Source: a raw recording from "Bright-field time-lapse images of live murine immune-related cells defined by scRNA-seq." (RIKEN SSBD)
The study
The depositors filmed single live mouse cells without labels, then isolated them with an automated cell picker and assigned each cell's type by single-cell RNA sequencing. One set covers three cell lines (T cell, leukemia, hematopoietic progenitor); the other covers primary blood CD4+ T, CD8+ T and B cells.

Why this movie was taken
It is one of many recordings pairing a cell's appearance over time with its sequenced type; it was not chosen for an event. This cell was typed as leukemia line; the lines were apparently imaged as a mixture (inferred from the file name). Greyscale transmitted light, Nikon Ti2-E, 20x objective, one focal plane; brightness is optical contrast and depends on focus, not a reporter. There are 30 frames, 1 min apart, 0 to 29 min. The field is 32 x 32 µm, enlarged 4x to 0.08 µm per pixel, with fixed contrast and no frames dropped or averaged. The crop appears re-centred on the cell in each frame (inferred), so travel across the dish cannot be read. Any other cell in view is of unknown type. No treatment or stimulus is recorded; medium, temperature and substrate are unknown.

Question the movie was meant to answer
What do the shape, outline and visible texture of this cell look like over 29 minutes, and do they change?

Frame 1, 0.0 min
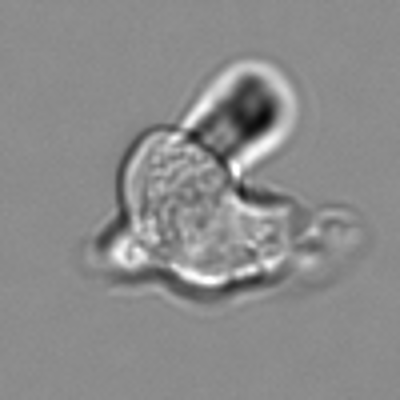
This is a single living mouse leukemia-line cell, typed by sequencing and filmed without labels, so contrast comes from refractive differences and focus. In blood-lineage cells generally, a thin actin cortex under the membrane, pulled by myosin II, sets the shape. Actin polymerisation pushes out sheets, while pressure can inflate blebs where membrane detaches from cortex. The recording asks how shape, outline and texture behave over 29 unstimulated minutes, as a morphological partner to the transcriptome.

The cell is already far from a resting sphere. Its body, roughly 13 µm across, is flattened enough to show a dense granular cytoplasm, probably mitochondria, vesicles and other organelles; no nuclear border can be assigned confidently. A smooth crescent along one flank excludes these granules, as an actin-rich margin or a broad bleb would. The opposite side extends into a blunt lobe ending in faint, thin material, and a small refractile knob sits at another corner. The cell is therefore polarised or irregularly spread, probably with some adhesion, but one frame cannot reveal direction of movement.

A smooth, blunt cylinder, about 9 µm long, abuts the body. Its contrast suggests it lies at a different height; it could be a large protrusion of this cell or a separate neighbour. Whether they move or deform together will help decide.

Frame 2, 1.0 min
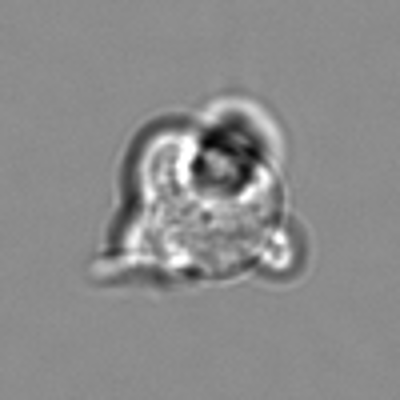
The cell remodels nearly its whole outline within a minute, which points to an active, contractile cortex rather than a stably spread shape. The long cylinder is now a short, rounded stub overlapping the body, still outside the focal plane. It has either been pulled back or tipped up toward the viewing axis, and one plane cannot separate these. Its changing together with the body favours a protrusion of this cell, though a neighbour lying on top is not excluded.

On the flank below it, the blunt lobe and its faint, thin tip have withdrawn, leaving a compact refractile knob beside a newly rounded, thin-edged margin. Myosin-driven retraction there, with pressure or actin growth rounding out the adjacent edge, would fit this speed. The clear crescent on the opposite flank is no longer distinct, so it was a transient margin. Below it, the former knob's corner now ends in a low, thin extension, possibly an adhesion or a retracting tail. The cytoplasm remains granular.

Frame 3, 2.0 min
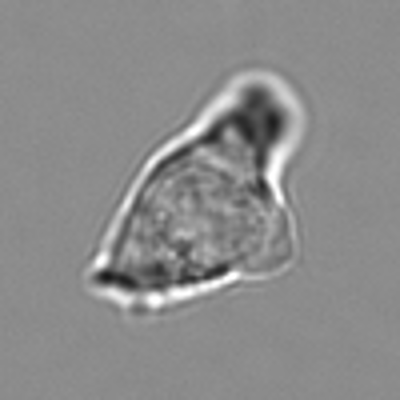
The cell pulls itself into a taut, roughly triangular shape about 20 µm from corner to tip, as expected if cortical tension acts between a few extended or anchored points. The flank that bulged a minute ago is now nearly straight, running from the low pointed corner to the out-of-focus projection. That projection now tapers smoothly into the body under one continuous outline. This strengthens the case that it belongs to this cell and has tipped back outward or re-extended, although a closely apposed neighbour is still possible.

Where the refractile knob sat, the cell now has a smooth, thin-edged lobe with few granules. Actin-driven spreading or a broad bleb could produce it, and one-minute sampling cannot tell which. A curved boundary inside the body, below the projection, might be the nuclear edge or a membrane fold. The opposite flank's rim has reversed contrast, so that edge changed height or focus; the finer-looking granularity need not mean the organelles reorganised.

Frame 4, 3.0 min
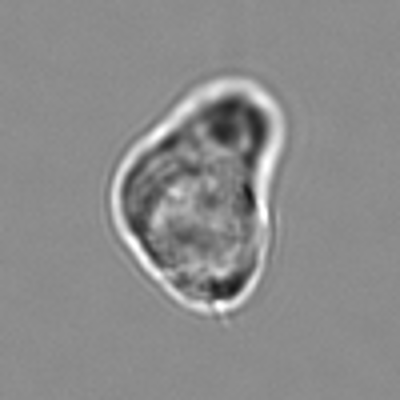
The cell lets go of its stretched triangular form and draws in to a smooth pear, about 18 µm long and 12-13 µm wide. The pointed low corner is gone and its flank now bulges outward, as expected if an attachment there released and cortical tension pulled the slack inward. A tiny refractile point with a faint, short thread remains at the end opposite the projection, possibly a retraction fibre or last tether. The thin, granule-poor lobe has also been resorbed or filled with cytoplasm. A refractile rim now borders most of the cell, consistent with a thicker, rounder body, though a focus shift could add to it.

The projection has shortened and broadened into the body under one outline, further favouring a part of this cell over a neighbour. Parallel arcs inside the bulging flank may be membrane folds left by retraction, or a nuclear edge. Rolling of a loosely attached cell could also explain some of the change.

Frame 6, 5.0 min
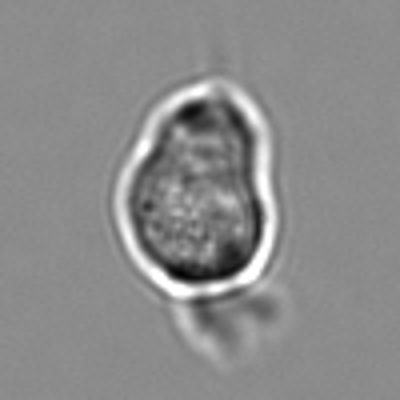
The cell now puts out new membrane at the end opposite the old projection, then partly reshapes it within a minute. At 4 min a smooth, rounded, granule-poor lobe about 5 µm across swells out beside the former tether, leaving a deep notch in the flank. By 5 min the notch has nearly smoothed out, and two blurred, fold-like flaps reach about 6 µm beyond the body at that end. Thin folded flaps suggest actin-driven ruffles lifted off the focal plane, although a pressure-driven bleb that collapsed into folds is possible.

The old projection persists as the narrow end of a compact pear, supporting its being part of this cell. Faint streaks beyond it may be thin, out-of-focus membrane or retraction fibres. The cell may have a protruding front and contractile rear, but re-centring hides any travel. The arcs inside the body have given way to fine granules, so they were probably transient folds or a focus effect.

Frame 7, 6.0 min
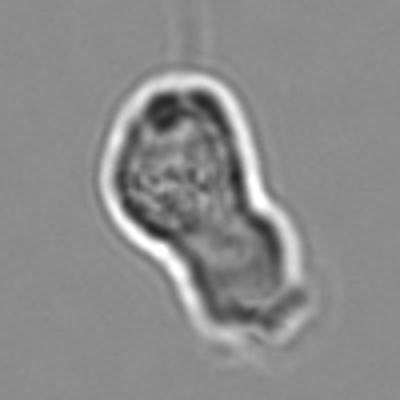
The cell enlarges its protrusion at the end that was ruffling, pushing out a broad lobe about 8 µm wide and 9 µm long and stretching from a compact pear to about 23 µm. The flaps have given way to this lobe, whose far margin is crumpled into folds with thin wisps beyond. That favours actin-driven extension over a collapsed bleb, although pressure from the body may help fill it, and part may have dropped into focus. One minute of growth does not show that this end is a lasting front.

A waist separates the lobe from the body, which has shortened. Cytoplasm has probably moved forward while most granules stay behind, perhaps held back by the nucleus or a cortical constriction. The old projection has been absorbed into a rounded rear, reversing the pear's taper. Paired faint streaks behind it are now more than twice as distinct and reach the edge of the field, consistent with a trailing out-of-focus tether drawn out as the cell advances, though better focus could also strengthen them. Re-centring leaves that advance unproven.

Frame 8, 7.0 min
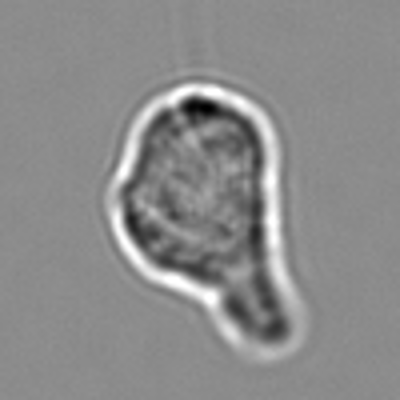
The cell does not keep its broad lobe as a front. Within a minute the lobe has narrowed to a blunt finger about 5 µm wide and 5-6 µm long. Its crumpled margin has become a smooth tip, suggesting that actin ruffling there stopped and the thin folds were withdrawn. The body has widened and filled in at the lobe's base, so cytoplasm either drained back from the lobe or the body pushed forward into it; re-centring hides which. The finger could be a collapsing protrusion or the start of a uropod-like tail.

Inside, a curved line now separates a rounded, finer-textured region from coarser cytoplasm toward the finger. This is a plausible nuclear edge, though a membrane fold or focus change could also produce it. A shallow indentation on one flank suggests uneven cortical tension. The streaks behind the opposite end are fainter, so the proposed tether remains uncertain.

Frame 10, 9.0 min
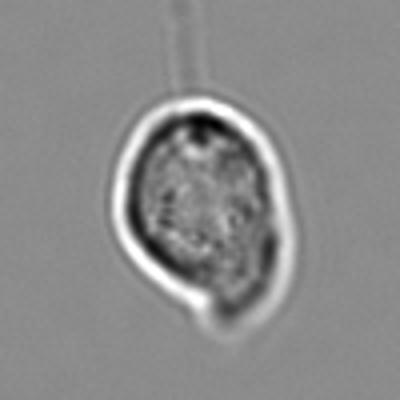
The cell keeps protruding at the same end, which now looks more like a recurrent front than the uropod-like tail I suggested for the finger. By 8 min the body has rounded into a smooth oval, and the finger has been replaced by a clear, granule-free bulge about 7 µm wide, with faint folded membrane beyond it. The body's curved border still runs across the bulge's base. This resembles a bleb, in which pressure lifts membrane off the cortex and organelles are held back, although a hyaline actin-rich lobe would look similar. By 9 min that border is gone and granules occupy the bulge's base, as if cytoplasm flowed in or the body moved forward, leaving one teardrop about 18 µm long.

At the opposite pole, the paired streaks have strengthened into a strand that meets the rim beside a persistent dense patch. This supports a trailing tether, though better focus could contribute. The arc I proposed as a nuclear edge did not persist.

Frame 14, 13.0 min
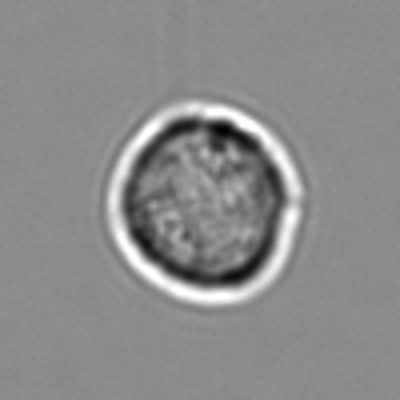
The cell gives up its elongated shape and rounds into a nearly smooth disc about 15 µm across, the simplest outline so far. It first pushed once more at the same end. By 10 min granular cytoplasm had filled the lobe, stretching the cell to about 20 µm. By 11 min the body had rounded up behind a constricted neck, leaving a clear, out-of-focus lobe bent to one side. Excluding organelles there again fits a bleb, though a hyaline actin-rich lobe remains possible. A minute later only a blurred bulge in the rim was left, and now that is gone too.

Recortication and myosin-driven retraction would explain this quick resorption, with more even cortical tension rounding the whole cell; the lobe tipping beneath the body could contribute. The recurrent front I proposed has therefore at least paused. The trailing strand fades mainly in the last minute, through release, thinning or defocus, while the dense patch near that pole persists. A small notch on one flank hints at local cortical activity.

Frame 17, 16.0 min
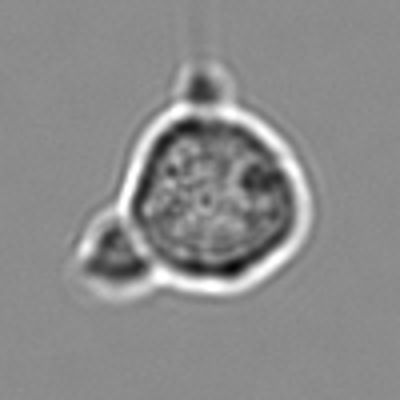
The cell's rounded state lasts only until 15 min before it protrudes again, now at two sites. At 14 min the outline turns slightly angular, and by 15 min a dent with a faint wisp marks one flank, so cortical tension there was already uneven. By 16 min a lobe about 6 µm wide has emerged from about that site, on the flank roughly 115° around from the strand, and a knob about 4 µm wide caps the pole where the strand meets the cell. The body's rim still crosses both bases, as when pressure lifts membrane off a persisting cortex into blebs; actin-rich lobes at another height could look similar. In Dictyostelium, blebs start preferentially where the outline is concave and leave the old cortex behind as an actin scar (PMC5532237), which would fit both the dent and the crossing rim.

Meanwhile the whole body turns. The dense patch, probably an organelle or vesicle cluster, travels about 5 µm along the cortex, mostly in the first minute, and the rest of the granular interior turns the same way by about 30° in that minute and 40-60° in all. This shared turn favours rotation of the body over cytoplasmic streaming. The patch is therefore not fixed to the strand pole. The strand keeps its direction and meets the knob, so if it is a tether its base must slide over the surface rather than be anchored in the turning cortex.

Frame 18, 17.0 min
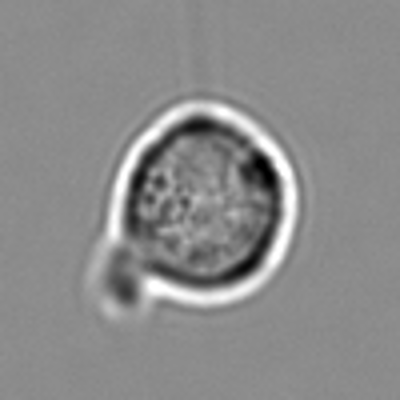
The cell withdraws one of its two new protrusions within a minute and shrinks the other, so neither becomes a stable front. The knob at the strand pole is gone, leaving only a gently peaked contour. The lobe has narrowed from about 6 to 4-5 µm and blurred, as if retracting or tipping out of plane. Fast resorption fits blebs regaining a contractile cortex, although withdrawn actin lobes would look similar. The body's rim no longer clearly crosses the remaining lobe's base: cytoplasm may now connect the two more openly, or the lobe may have changed height.

The strand is somewhat fainter but still runs up to the rim, ending at the peak where the knob had been. A taut tether pulling on the surface there would explain the peak, though a resorbing knob could leave the same contour. The dense patch lies closer against the cortex but has not travelled farther around it, so the body's rotation has at least paused. Discrete vesicle-like granules now stand out on the opposite side, beside a finer-textured region that could be nucleus, though focus may explain this contrast.

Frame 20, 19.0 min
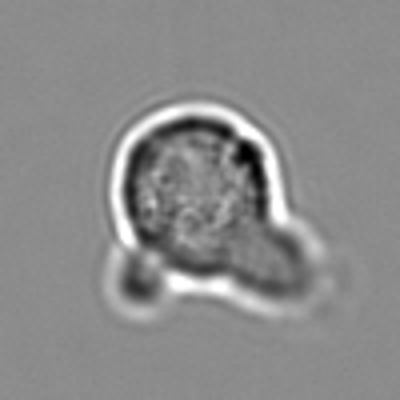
The cell opens a second large protrusion while keeping the first, so it now pushes out at two sites on the side opposite the strand. By 18 min a smooth lobe about 6 µm wide has swollen through a gap in the body's rim, joined by an open neck. By 19 min the neck has widened and the lobe has swung outward, with faint folded membrane beyond its tip. Fine, granule-poor cytoplasm fills it while the body narrows by only about 1 µm, suggesting that contraction drives a modest volume of fluid through a locally weakened cortex and organelles lag behind. The folds suggest that actin ruffling may contribute.

The older lobe persists as a rounded knob about 4 µm across, so my suggestion that it was retracting looks wrong. At the opposite pole, the peaked contour relaxes into a dome as the strand nearly vanishes; release of a tether would explain both, though defocus could hide the strand. The dense patch stays near the cortex, now beside a small indentation in the rim.

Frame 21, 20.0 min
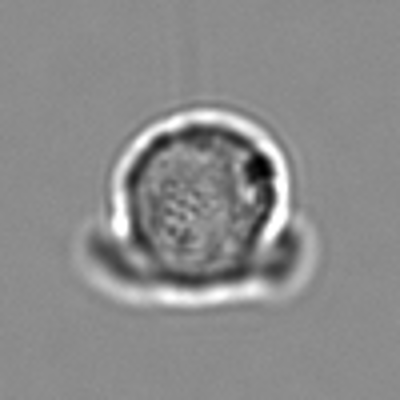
The cell closes off its newest lobe within a minute. The open neck is gone, the body's dark rim again crosses the base, and only a blurred knob projects about 2-3 µm past the flank. Recortication with myosin-driven return of cytoplasm would fit, and the body regaining about half of the width it had lost is consistent with that; the lobe tipping out of plane could contribute.

The older knob has instead spread into a low, blurred flap on the opposite flank. The concave margin between the two has filled in, so one nearly continuous edge, about 19-20 µm across, now underlies the body. The cell may be merging both sites into a single broad front, perhaps an actin-rich sheet at another height, rather than running two independent blebs.

Faint paired streaks reappear at the opposite pole, so the tether release I suggested looks less likely than defocus. The dense patch stays at the cortex, now more compact, beside a bright, possibly vesicular spot.

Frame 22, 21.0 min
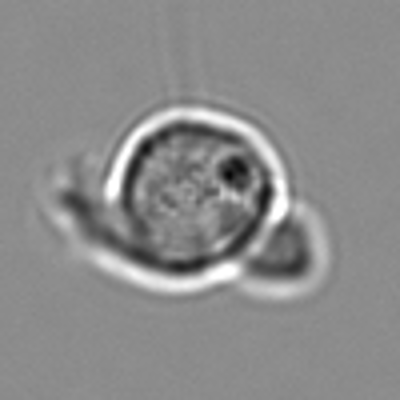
The cell keeps its two protrusion sites separate, so the merger into one broad front that I suggested at 20 min did not hold. On the flank nearer the dense patch, the blurred knob re-expands into a blunt lobe reaching about 4 µm past the body, with a notch at its base and the body's rim still intact between them. That fits pressure reinflating a bleb across a persistent cortex, although a lobe swinging back toward focus would look similar. On the opposite flank, the low flap lengthens into a tapering sheet about 5 µm beyond the body, ending in faint folds, which favours actin-driven ruffling. The cell may therefore use both mechanisms at once.

The dense patch moves about 2 µm inward from the cortex and resolves into a rounded body roughly 2 µm across, with darker grains inside. This suggests a vesicle cluster or a lysosome-like compartment, carried by flow or transport. The paired streaks strengthen and reach the rim again, so the strand was not lost.

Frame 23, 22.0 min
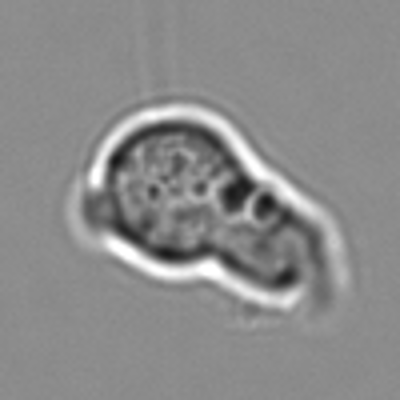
The cell resolves its two-site state by committing cytoplasm to the lobe nearer the dense patch and withdrawing most of the other. The rim that separated lobe from body is gone, leaving an open waist about 8 µm wide, and fine granular cytoplasm fills the lobe, so the whole cell stretches to about 23 µm. The body narrows slightly, which fits myosin-driven pressure pushing contents through a cortex that has broken down or been remodelled there. A thin curved flap and faint folds lie beyond the lobe, so actin ruffling probably contributes; the pure bleb reading I favoured for this site is too simple.

On the opposite flank, the tapering sheet has shrunk to a blunt knob about 2 µm long, so it was not a stable front.

The dense compartment now appears as two rounded bodies, each about 2 µm across, at the waist. They could be separated vesicles or lysosome-like organelles that previously overlapped in depth; fission cannot be concluded. Their position suggests cytoplasmic flow is carrying them toward the lobe.

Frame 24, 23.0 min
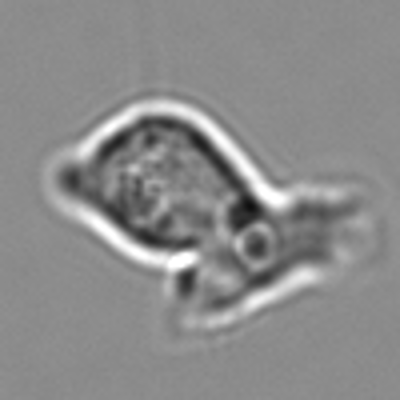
The cell spreads its granular lobe sideways into a broad, fan-like front, becoming more clearly polarised than at any earlier point. One arm reaches away from the body and the other bends back along the flank, together spanning about 18 µm; overall cell length is now about 26 µm. The blurred, folded far margin of the outward arm favours actin-driven spreading, with cytoplasm entering through a neck still about 7 µm wide.

At the opposite pole, the body tapers into the small knob, which now looks more like a contracting rear or short uropod-like tail than the remnant of a failed front I described. Coarse granules crowd toward that end, leaving finer-textured cytoplasm, possibly over the nucleus, nearer the front.

The two dense compartments stay paired at the neck, supporting two separate organelles. One now shows a refractile ring, as a large vacuole would, though focus contributes. Their lingering at the neck weakens my suggestion that flow was sweeping them into the lobe. The strand is fainter but still ends at the rear compartment, away from the new front.

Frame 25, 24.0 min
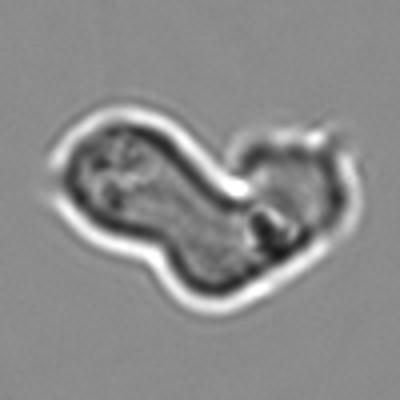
The cell moves much of its body contents into the fan it opened a minute ago, turning from a round body with a front into a bent, dumbbell-like tube about 25 µm long. The rear compartment narrows by about 1 µm, to 9-10 µm. The arm that bent back along the flank loses its cleft and fills with fine cytoplasm, continuous with the rear through a broad waist. Rear contraction driving contents forward through an opened cortex would fit, though the measured narrowing is small. The smooth region spanning the waist could include a deforming nucleus, but no border proves it.

The outward arm has swung toward the opposite flank, becoming a rounded, granule-poor lobe about 8 µm wide with a still-ruffled edge, so the front is probably turning. Coarse granules stay at the rear, where the knob has been absorbed into a rounded end; my uropod-like tail was therefore short-lived. The dense compartments now press against the outer cortex at the lobe's base and no longer resolve as two, which overlap or defocus could explain without fusion.

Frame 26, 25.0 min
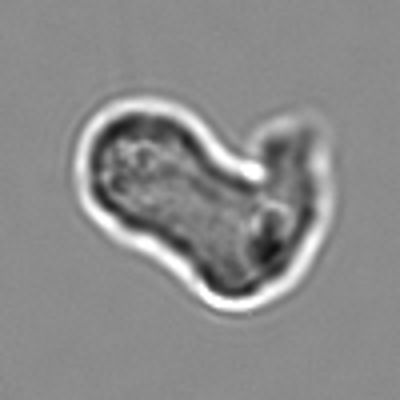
The cell shortens from about 25 to 20 µm and stops driving its contents forward: the rear compartment stays about 9-10 µm wide, while the waist fills out and its concave flank straightens. Cortical tension shortening the whole cell would fit better than contraction confined to the rear.

The outward lobe narrows from about 8 to 5-6 µm and becomes a blurred, bent projection ending in a soft, faint tip. It has either partly withdrawn or tilted out of plane, so the turning front I proposed looks less established. The deep notch at its base persists, so the lobe has not merged back into the body.

The rear rim, interrupted at its pole a minute ago, is now continuous. Release of a last tail contact could explain this, but so could focus. Coarse granules still crowd there. The dense compartments sit slightly inside the cortex, with a pale, ring-edged part beside a darker part, again favouring two overlapping organelles over fusion.

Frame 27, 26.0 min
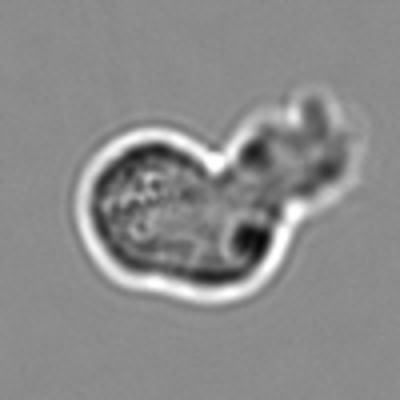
The cell re-extends the bent lobe and draws the rest of itself into a compact body, so the front I called less established at 25 min has recovered rather than withdrawn. The lobe widens from about 5-6 to 7-8 µm and reaches roughly 9 µm past the body. Its crumpled far margin carries a narrow finger-like fold, which favours actin-driven ruffling over a smooth bleb. Part of the gain may be the lobe tilting back toward the focal plane.

The bent tube has become a broad bean-shaped body, its rear wider than the earlier 9-10 µm. A second notch now faces the first, leaving an open neck about 6 µm wide. Cortical constriction there would fit, as would a lobe simply narrower at its base than the rounding body.

Coarse granules stay at the rear, including one ring-edged vesicle. The dense compartments remain on the body side of the neck, against the cortex, so they still do not follow cytoplasm forward. They look darker and side by side, consistent with two organelles.

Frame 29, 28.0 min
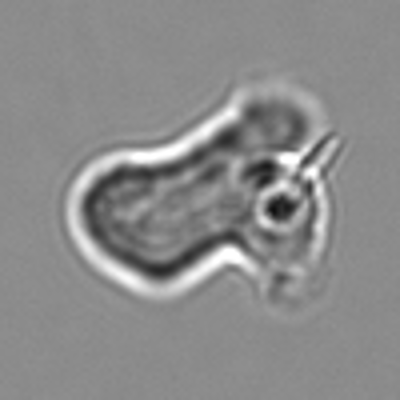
The cell briefly retracts its bent lobe, then rebuilds a broader front and carries the dense compartments into it. At 27 min the body fills out and the lobe is reduced to a short, blurred cap. By 28 min, an open waist about 9 µm wide leads into a front roughly 19 µm across, with a rounded lobe on one side and a faint, thin one on the other. Actin-driven spreading ahead, perhaps with pressure from the tapering rear, would fit.

The compartments, now clearly two, lie beyond the waist, so my reading that they do not follow cytoplasm forward no longer holds. One has a striking refractile ring, as a large vacuole or ingested particle would, though focus affects it. A straight, sharply focused spike about 4-5 µm long projects beside them. It could be a bundled protrusion, a retraction fibre, a membrane fold seen edge-on or an attached particle; another cell of this line shows similar spikes where thin membrane folds at its tip. It is unlikely to be the earlier strand, whose last faint traces, at 24-26 min, lay beyond the rear compartment.

A rim gap on one flank at 27 min has closed, consistent with transient local cortical remodelling or defocus.

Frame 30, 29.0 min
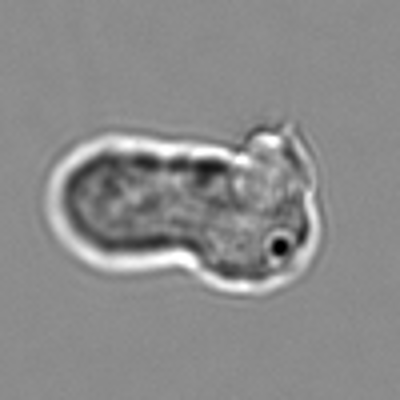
The cell consolidates its fan into a filled front, ending the recording as a clearly polarised, two-part body about 22 µm long. The front narrows from about 19 to 13 µm as its faint side lobes are drawn in or come into focus. Fine granular cytoplasm now fills it through a waist still about 9 µm wide, and the rear slims to about 10 µm, as rear contraction driving contents forward would produce. Three dark patches beneath one rear flank may be cortical wrinkles from that contraction, or organelles.

The ringed compartment shifts about 3 µm across the front and remains near its leading margin, supporting carriage with the cytoplasm. Its partner is no longer identifiable, which does not show fusion. The straight spike is gone; a thin, curved flap edges the front nearby, so a membrane fold seen edge-on now seems likelier than a rigid attached particle.

Over 29 minutes, shape changes almost every minute, while polarity is only intermittently sustained.

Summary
This leukemia-line cell behaves as a soft body whose outline is continually renegotiated, probably between myosin-driven cortical tension, pressure-filled blebs and actin-driven ruffles. None of these molecules is labelled, so the mechanisms are inferred from shape and speed. At 0-3 min the cell draws an irregular, spread form with a long projection into a pear. At 4-11 min it repeatedly protrudes at one end, reaching about 23 µm at 6 min, and then rounds up by 13 min to a disc about 15 µm across. While round, its body and granules turn together by about 40-60° between 13 and 16 min. From 16 min protrusions reopen at two sites and compete. At 22-24 min cytoplasm enters one lobe, which spreads into a fan-like front while coarse granules stay behind. That front shrinks at 25 and 27 min, recovers at 26 and 28, and ends at 29 min as a filled, two-part body about 22 µm long. Dense compartments linger at the waist from 22 min and lie clearly within the front only at 28-29 min. Granule-free lobes fit blebs and crumpled margins fit ruffles, so the cell probably uses both.

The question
The movie answers the question clearly for shape and outline, and only partly for texture. The cell changes almost every minute: irregular at 0 min, elongated at 6, nearly round from 13 to 15, fan-fronted at 23 and two-part at 29. Lobes usually last one to a few minutes, and no single shape represents this cell. Granular cytoplasm persists, and granules are often sparse in new lobes and crowded at the rear at 23-25 min. Rim contrast and fine grain also vary with height and focus, so finer texture changes are unproven. The nucleus is never securely outlined, and re-centring hides migration. One cell cannot show what is typical of its line: of two other leukemia-line recordings, one cell stays round for all 29 minutes and another stays elongated in most frames.

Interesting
1. A ring-edged compartment about 2 µm across, distinct at 23 min and near the front at 29, could be a lysosome-like vacuole, a lipid droplet or an ingested particle. Its presence is fairly certain, but its identity and its continuity with the early dense patch are not. LysoTracker, a lipid dye and fluorescent dextran uptake would separate these options.

2. The cell rounds up around 13 min and then repolarises with no recorded stimulus, which could reflect spontaneous cycles of cortical contractility. The shape change is certain, the cycle only a guess. Longer, faster imaging of actin and myosin reporters, with and without a ROCK or Arp2/3 inhibitor, would test it.

3. A faint paired streak points away from the tip of the first projection from 1 min, is strongest at 6-12 min and can still be traced beyond the rear at 24-26 min. It always ends at the cell and never shows on its far side, and four other recordings free of attached fibres lack it, so a long out-of-focus tether or attached filament is more likely than a line across the dish or a processing artefact. It keeps its direction while the body rotates at 13-16 min, so it is not anchored in one patch of cortex; a tether base that slides, or a filament the cell only touches, remains possible. My confidence is moderate. Uncropped frames and a membrane dye with z-stacks would decide.

